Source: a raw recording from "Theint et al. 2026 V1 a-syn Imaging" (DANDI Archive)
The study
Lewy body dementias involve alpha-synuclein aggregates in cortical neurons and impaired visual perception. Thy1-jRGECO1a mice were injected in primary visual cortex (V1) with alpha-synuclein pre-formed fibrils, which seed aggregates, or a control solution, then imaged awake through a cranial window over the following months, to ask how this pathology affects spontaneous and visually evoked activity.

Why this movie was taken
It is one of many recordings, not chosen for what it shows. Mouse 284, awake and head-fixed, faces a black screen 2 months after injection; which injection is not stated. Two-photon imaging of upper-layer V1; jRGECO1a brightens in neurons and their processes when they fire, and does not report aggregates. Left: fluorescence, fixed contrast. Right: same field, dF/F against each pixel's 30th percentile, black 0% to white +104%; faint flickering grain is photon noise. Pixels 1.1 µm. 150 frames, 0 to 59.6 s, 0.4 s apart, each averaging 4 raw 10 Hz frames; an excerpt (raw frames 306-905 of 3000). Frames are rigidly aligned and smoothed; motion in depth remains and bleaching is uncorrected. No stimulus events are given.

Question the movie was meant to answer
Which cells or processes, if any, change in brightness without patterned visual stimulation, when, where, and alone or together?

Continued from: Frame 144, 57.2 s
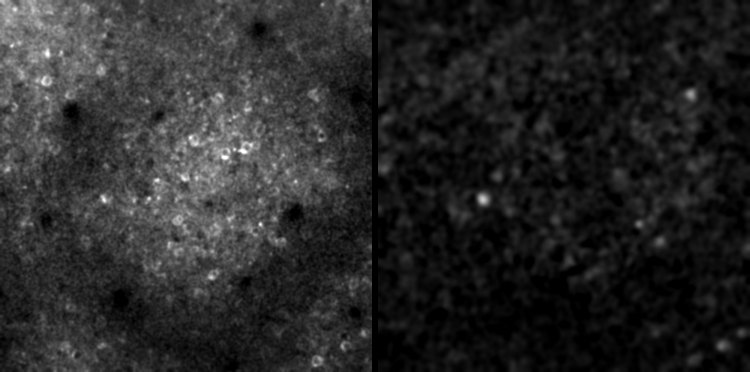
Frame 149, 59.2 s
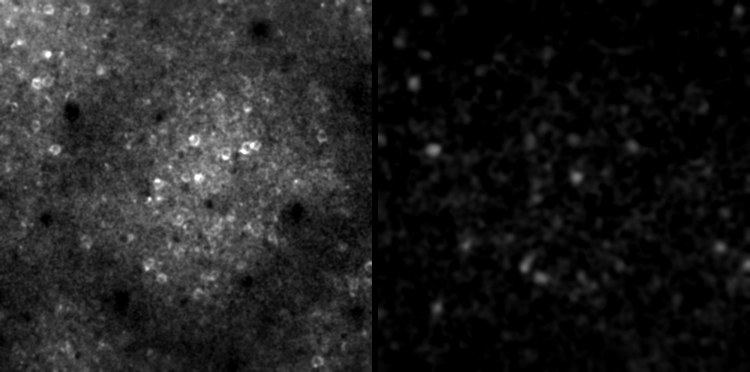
The network stays sparse, with active neurons changing almost every 0.4 s. The soma left of the cluster, already rising at 57.2 s, peaks at 57.6 s as the soma below the upper-left vessel brightens abruptly. The vessel-side cell then halves in each sample, to a ring at 58.0 s and a faint one at 58.4 s, as expected for calcium clearance. Neuropil is still about 6% above baseline at its peak but no longer rising, so a mild shared drive may have helped this burst without timing it.

At 58.0 s neuropil is modestly raised near the upper right but low below, suggesting brief local input. A soma above the upper-left vessel stays active through 58.4 s, when others at the upper-left edge and beside the right vessel brighten. Two compact spots flare at 58.8 s, one with a faint process, possibly a dendrite; both fade by 59.2 s.

At 59.2 s the central soma and the vessel-side cell are moderately bright while neuropil is low. The rings at the lower left belong to cells that fired earlier and are faintly visible at rest, and the structure is steady from 58.8 s, so brief spiking is the likelier reading, though the rises are small.

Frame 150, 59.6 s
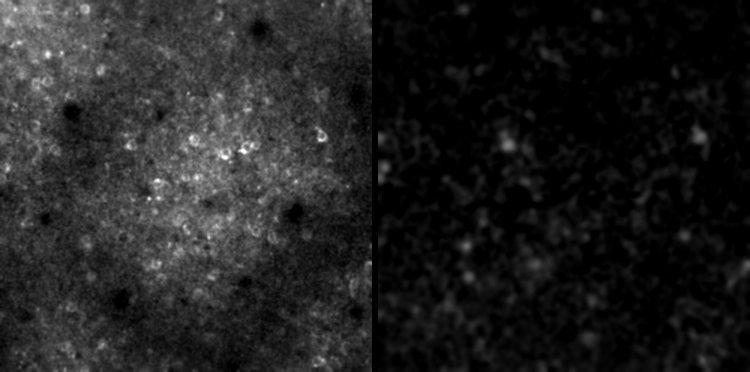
The network ends the excerpt as it spent most of it, with a few neurons weakly active and neuropil near baseline. The vessel-side soma and the central soma both lose their dF/F within 0.4 s. The vessel-side cell fades to its usual faint ring, so calcium clearance after a few spikes is a sufficient explanation. The lower-left rings of 59.2 s also fade, and the resting structure changes slightly, so a small tissue movement may speed these falls.

The ring-shaped soma right of the cluster, which burst at 52.8 s, brightens moderately, so brief spiking is likely there. Another left of the cluster, active at 12.4 and 14.0 s, rises too, but its ring also sharpens, so focus may contribute.

Overall, this movie shows sparse, rotating somatic firing with brief shared episodes: a large field-wide one at 31.2 to 33.2 s, partly confounded by depth motion, and a small, steadier one in the cluster at 50.0 s. Without the injection's identity or a comparison animal, it cannot say whether alpha-synuclein shapes this pattern.

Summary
Excitatory neurons in upper-layer V1 spike, calcium enters, and jRGECO1a brightens and then fades as calcium is cleared. After strong bursts here, somatic signal typically halves in each 0.4 s sample, about as fast as published jRGECO1a decay allows (half-decay 0.1 to 0.4 s in V1 [PMC6181368, PMC4846379]), so abrupt fading does not require a focus change. The network mostly fires sparsely, with typically about three clearly active somata at a time, and the active set changes within one or a few samples. Some cells return throughout: the isolated soma below the upper-left vessel bursts at 1.6, 2.4, 4.8, 8.4, 17.2, 31.2, 34.4, 54.8 and 57.6 s, and the soma below the cluster at 3.2, 31.2 and 34.4 s. The largest shared event begins at 31.2 s, when neuropil jumps 13% across the field, peaks at 32.0 s (24%, roughly 30 somata standing out) and is back to baseline by 34.0 s. A smaller event at 50.0 s lights at least six somata together. Weaker neuropil rises occur near 0.8, 7.6, 8.8, 26.0, 47, 55.2 and 57.2 s, and lulls near 14.8, 36.6, 51.2 and 56.8 s. Bursts such as that at 52.8 s occur without a neuropil rise, so local drive or intrinsic spiking probably matters alongside shared input. The one clear, sustained depth shift is at 31.2 to 34.8 s; elsewhere the resting structure is nearly steady.

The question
The movie answers this partly. Without patterned stimulation, scattered somata across the field brighten, mostly alone or in small groups with differing time courses. Neuropil joins intermittently, most strongly at 31.2 to 33.2 s. That event is partly confounded: only about a third of its bright somata are visible at rest, but neuropil falls from 24% to 14% between 32.0 and 32.8 s while the displaced tissue holds steady, so real activity contributes. The most secure individual events are in cells already in focus: the soma at the cluster's lower left (0 to 3.2 and 31.6 to 32.8 s), the soma below the cluster (34.4 to 36.0 s), the ring-shaped soma right of the cluster (52.8 to 54.0 s) and the 50.0 s group. Least secure is the turnover at 33.2 to 34.4 s. Thin processes appear, but none shows secure activity separate from focus. The movie cannot show cause, coupling or any effect of alpha-synuclein.

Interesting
1. The largest field-wide rise coincides with the clearest depth shift. Running can displace V1 by several microns [PMC7318612], so movement or arousal might lie behind both. In two of three other black-screen recordings of this dataset the largest neuropil rise also came with a structural shift, but in the third it did not. Elsewhere, excitatory V1 cells responded little to running in darkness [PMC5030095]. Confidence is low to moderate; simultaneous running and pupil recording, with volumetric imaging or a calcium-insensitive second fluorophore, would test this.

2. A few central ring somata are unusually bright at rest. One barely changes (at most about 30% dF/F), yet its neighbours burst, at 2.4 and 20.8 s in one and at 50.0 s in others, so high resting signal does not mean silence. They might express more sensor, hold higher resting calcium or contain unresponsive sensor; jRGECO1a is known to accumulate in lysosomes [PMC4846379]. The persistence is fairly certain, the cause unknown. Lifetime imaging with a suitable calcium sensor, or targeted electrical recording, could separate these, and later histology could check for aggregates.

3. Some bursting cells change from rings to filled discs and back (32.0 to 32.8 s), while others stay rings at their peak (52.8 s). Cytoplasmic calcium signal from above and below probably masks the nucleus, helped by display saturation, though nuclear sensor is possible. I am moderately confident of masking; high-resolution z-stacks with a nuclear marker would test it.

